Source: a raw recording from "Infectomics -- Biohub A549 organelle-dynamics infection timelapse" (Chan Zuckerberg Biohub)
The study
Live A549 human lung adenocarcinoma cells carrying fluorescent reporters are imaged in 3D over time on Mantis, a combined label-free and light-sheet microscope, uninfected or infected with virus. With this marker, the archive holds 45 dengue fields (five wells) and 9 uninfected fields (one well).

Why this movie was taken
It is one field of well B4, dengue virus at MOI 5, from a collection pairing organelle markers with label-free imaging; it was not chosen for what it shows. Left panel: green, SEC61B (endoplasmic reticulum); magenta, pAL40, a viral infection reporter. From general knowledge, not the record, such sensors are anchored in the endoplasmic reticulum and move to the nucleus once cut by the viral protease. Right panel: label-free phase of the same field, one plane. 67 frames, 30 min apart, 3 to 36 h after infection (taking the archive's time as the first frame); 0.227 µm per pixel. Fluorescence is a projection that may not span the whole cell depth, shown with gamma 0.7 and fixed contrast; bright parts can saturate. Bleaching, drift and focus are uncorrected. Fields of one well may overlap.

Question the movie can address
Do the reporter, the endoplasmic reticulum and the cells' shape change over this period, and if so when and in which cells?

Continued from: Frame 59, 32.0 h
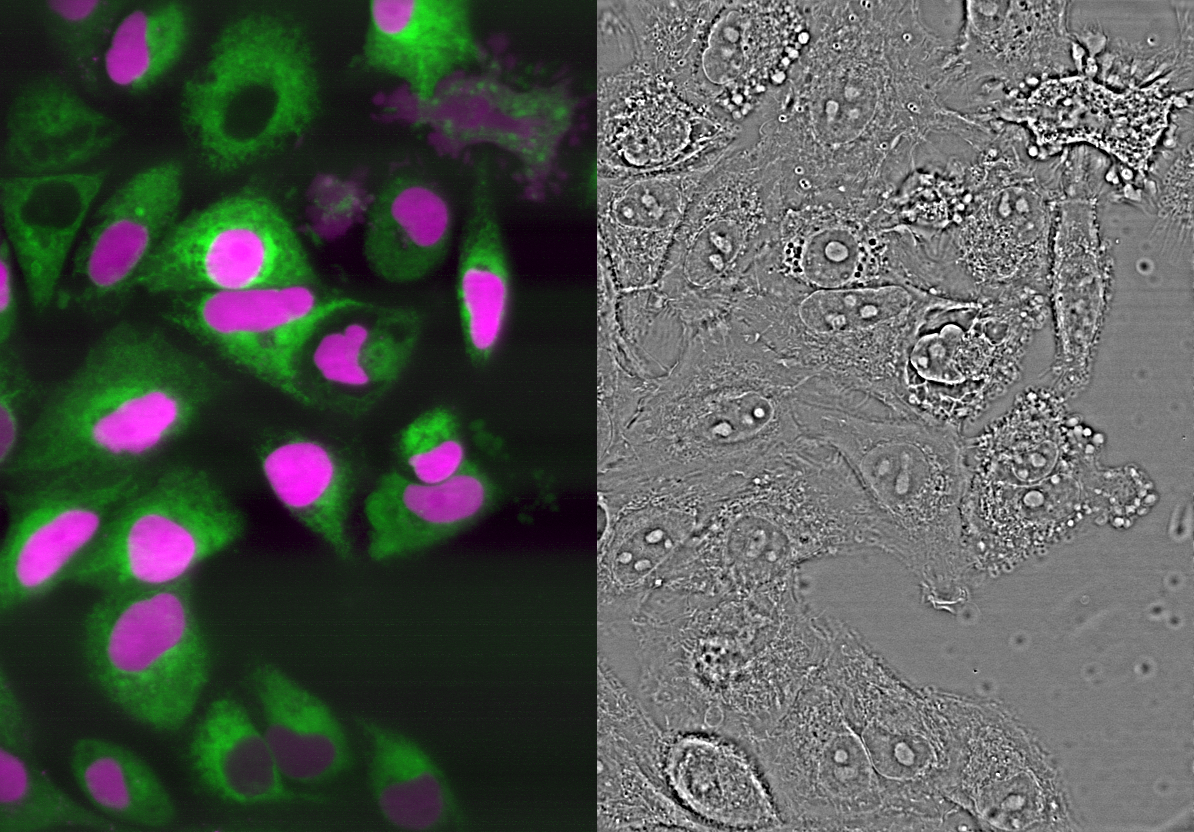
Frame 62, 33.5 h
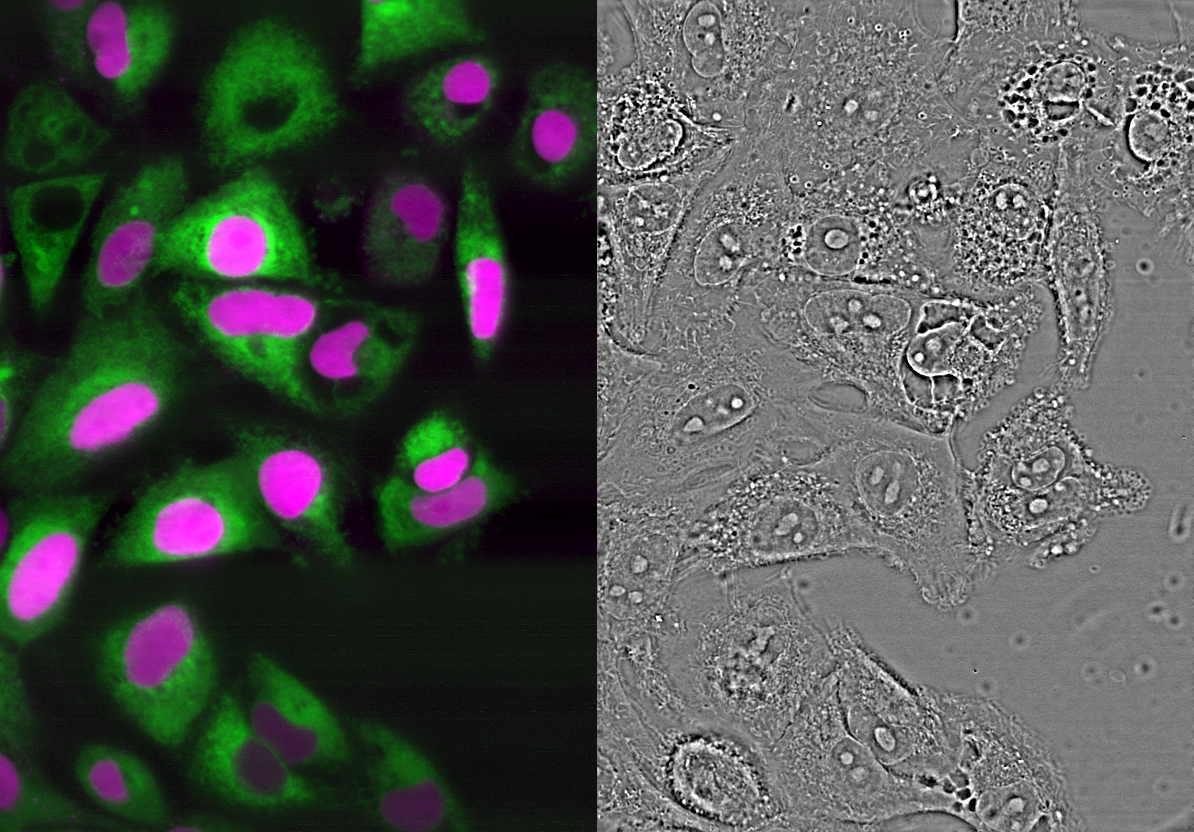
The upper-right cell completes its division despite its violent blebbing. By 32.5 h it is two separate daughters, each with a pAL40-filled nucleus, and these nuclei brighten by 33.0 h, as expected of re-import after the envelope closes. The coarse SEC61B bodies of its mitosis suggest real ER disruption: both daughters begin with sparse, granular ER, which is only partly restored by 33.5 h, and are packed with vacuoles. Virus-related stress is possible but unproven.

Their neighbour, the survivor of the upper-right pair, may now be failing. It fills with vacuoles by 33.0 h, and its nuclear pAL40 drops by about a quarter in the next half hour as SEC61B dims further, although the nuclear outline persists. Membrane leakage or falling expression could explain this. The corpse beside it loses nearly all pAL40.

The notched cell keeps its vacuoles and indented nucleus. The three lower nuclei stay dim, and the middle one bends, so shape there can change without stronger cleavage.

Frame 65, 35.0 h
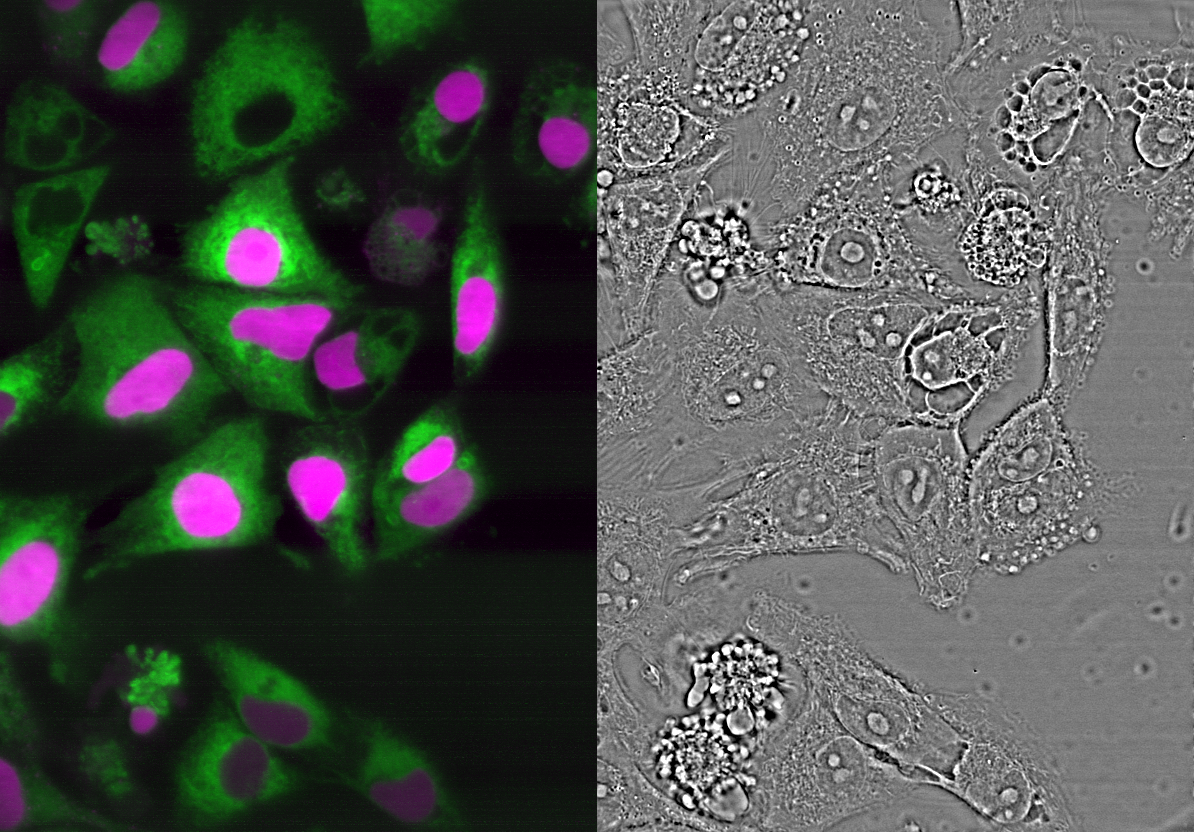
Cell death now accelerates: three reporter-positive cells collapse within the same half hour. At 34.5 h the lens-shaped cell, the formerly ER-capped cell above it and the cell left of the triangular daughter all still have intact pAL40-filled nuclei. By 35.0 h each is a cluster of blebs. The upper of the two adjacent lower cells, which had carried the earlier corpse's remains, keeps SEC61B fragments and one compact pAL40 body, probably a condensed nuclear remnant, while the other two lose nearly all reporter. Apoptosis fits best, though the violently blebbing mitosis at 32.0 h shows that a single frame is limited evidence. Dengue is a plausible but unproven cause, and many brighter nuclei survive.

The failing upper-right survivor follows a slower course. It condenses and blebs from 34.0 h, its nucleus shrinks and its pAL40 spreads into the cytoplasm as the total falls. A brighter nuclear region remains, so a leaking nuclear envelope is more likely than full breakdown, unless rounding has only blurred the nucleus. Vacuoles in its recently divided neighbours enlarge, perhaps by fusion, with their nuclei intact. A top-left cell that was already beaded some hours ago blebs strongly again but keeps its nuclear pAL40, so its fate is open.

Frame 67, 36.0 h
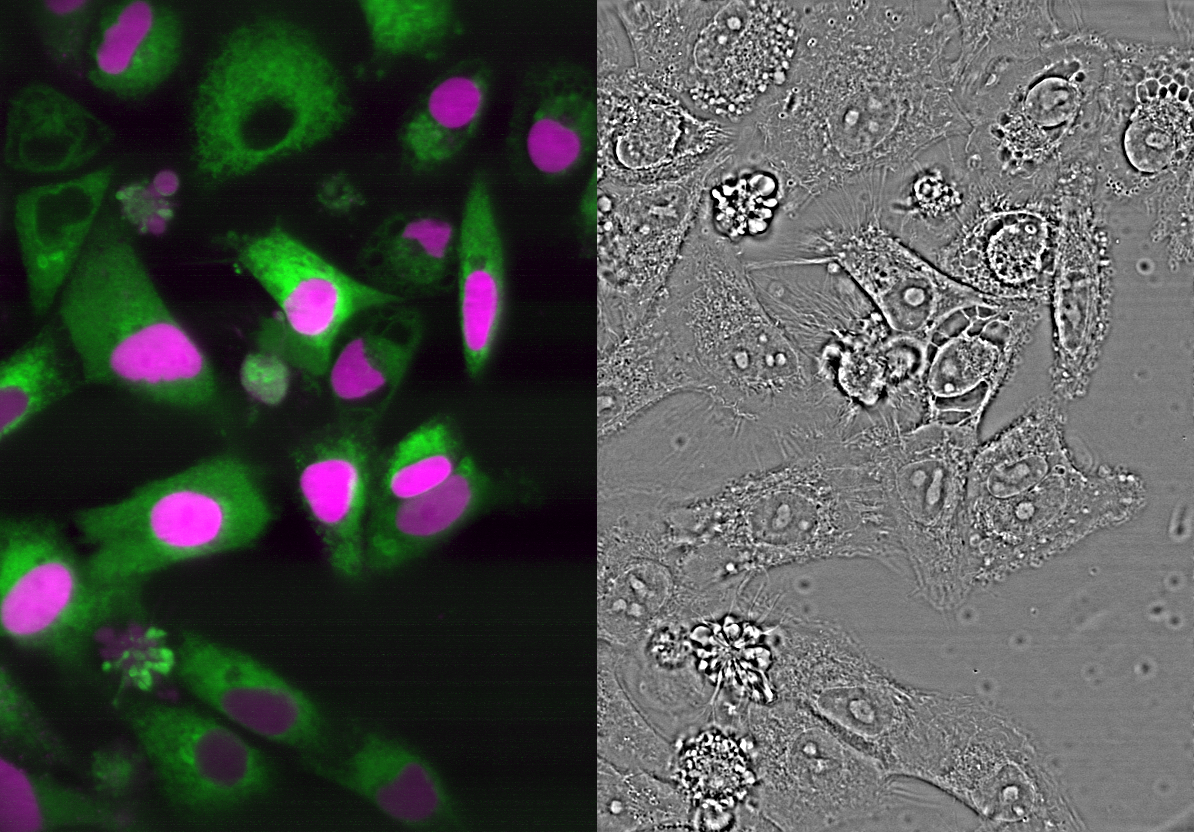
Another reporter-positive cell probably dies, while one that seemed to be failing partly recovers. The central cell between the triangular daughter and the notched cell is spread at 35.0 h. By 35.5 h it has pulled in and its nucleus is crumpled but still full of pAL40. By 36.0 h only rounded, blebbing remains are left, with weak SEC61B and diffuse pAL40. Loss of most reporter, rather than redistribution as in earlier mitoses, favours apoptosis, though one frame of collapse is limited evidence. The three collapsed cells of 35.0 h stay fragmented, supporting death.

The upper-right survivor regains a clear, notched pAL40-filled nucleus and lacy SEC61B around vacuoles. Its nucleus now covers about half its 33 h area and its total pAL40 is less than half, so an envelope leak that resealed and re-imported the remaining reporter would fit; recovery is incomplete. Vacuoles also shrink in one recently divided neighbour, suggesting reversible swelling.

The three lower nuclei end dim, though still brighter than their cytoplasm. Overall, nuclear pAL40 rose from about 8 h in many cells and clustered deaths came late, without uniform ER remodelling; dengue remains a plausible but unproven cause of death.

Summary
Dengue makes its proteins on ER membrane. If pAL40 is an ER-anchored sensor, viral protease should free it to enter the nucleus. At 3 h, pAL40 lies mainly in the cytoplasm and puncta, and SEC61B forms an orderly mesh. From about 8 h, central cells gain nuclear pAL40 as their cytoplasm loses it, and by 14 h most reporter-positive cells share this pattern. Recent daughters keep gaining until about 20 h, after which many nuclei slowly fade. The lens-shaped cell follows at about 18–21 h; three lower nuclei stay dim but come to outshine their cytoplasm several-fold. Cells with nuclear pAL40 keep dividing, the last at 31–32.5 h. At mitosis the reporter spreads through the cell, then refills daughter nuclei within about an hour, as expected of a soluble pool that is re-imported. ER caps, vacuoles and blebs come and go in individual cells. Six reporter-positive cells probably die: at 26.0 h, 28.5 h, three at 35.0 h and one at 36.0 h. Many cells with bright nuclei survive.

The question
Largely yes. pAL40 shifts to the nucleus from about 8 h in most cells that express it (compare 3.0 and 14.0 h), later in the lens-shaped cell (22.5 h). In three uninfected fields from one well, pAL40 nuclei stay darker than their cytoplasm through 36 h, while a dengue field from another well shows the same shift, so infection is its likely cause. A published sensor of this design also moves from about 8 h after dengue infection, in another cell line, and not in mock cells (PMC9640912). The pAL40-poor cells cannot report. SEC61B changes locally, as caps, strands around vacuoles or fragments in dying cells, with no uniform remodelling. Its brightest regions fall by about a fifth here but by more than half in two uninfected fields, so some perinuclear ER may be kept or gained, as that study found; fine replication sites would not be resolved. Shape changes mostly follow division, movement, vacuolation (30.5 h) and late death (36.0 h). Strong blebbing and vacuoles spread late in both dengue fields but not in the uninfected ones, which fill in instead. That links late damage to infection, but does not prove protease cutting or the cause of any one death. A minority of nuclei saturate after about 15 h.

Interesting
1. pAL40 puncta fall to about half by 14 h, to under a tenth by 22.5 h, and are gone by the end. They also decline in uninfected fields, but more slowly, with about a fifth of the bright ones left at 36 h. Turnover, dilution or bleaching must therefore contribute, and infection may speed the loss. Test with a lysosome marker and a cleavage-resistant reporter.

2. Large vacuoles swell and shrink, deforming some nuclei, in reporter-positive cells and in a pAL40-poor sister. They may be swollen endosomes or dilated ER. I am confident they are reversible, but not of their origin. Test with endosome and ER-lumen markers and viral antigen staining.

3. Nuclear pAL40 brightness does not predict death, and three cells collapse within one half hour. One had probably engulfed the first corpse, whose granular remains moved with its nucleus from 30.0 to 34.5 h. Death may depend on viral load, stress or a shared insult, though light alone is unlikely, since uninfected fields imaged alike stay healthy. Confidence is moderate, given few deaths. Test with a caspase reporter, viral RNA staining and protease inhibition.

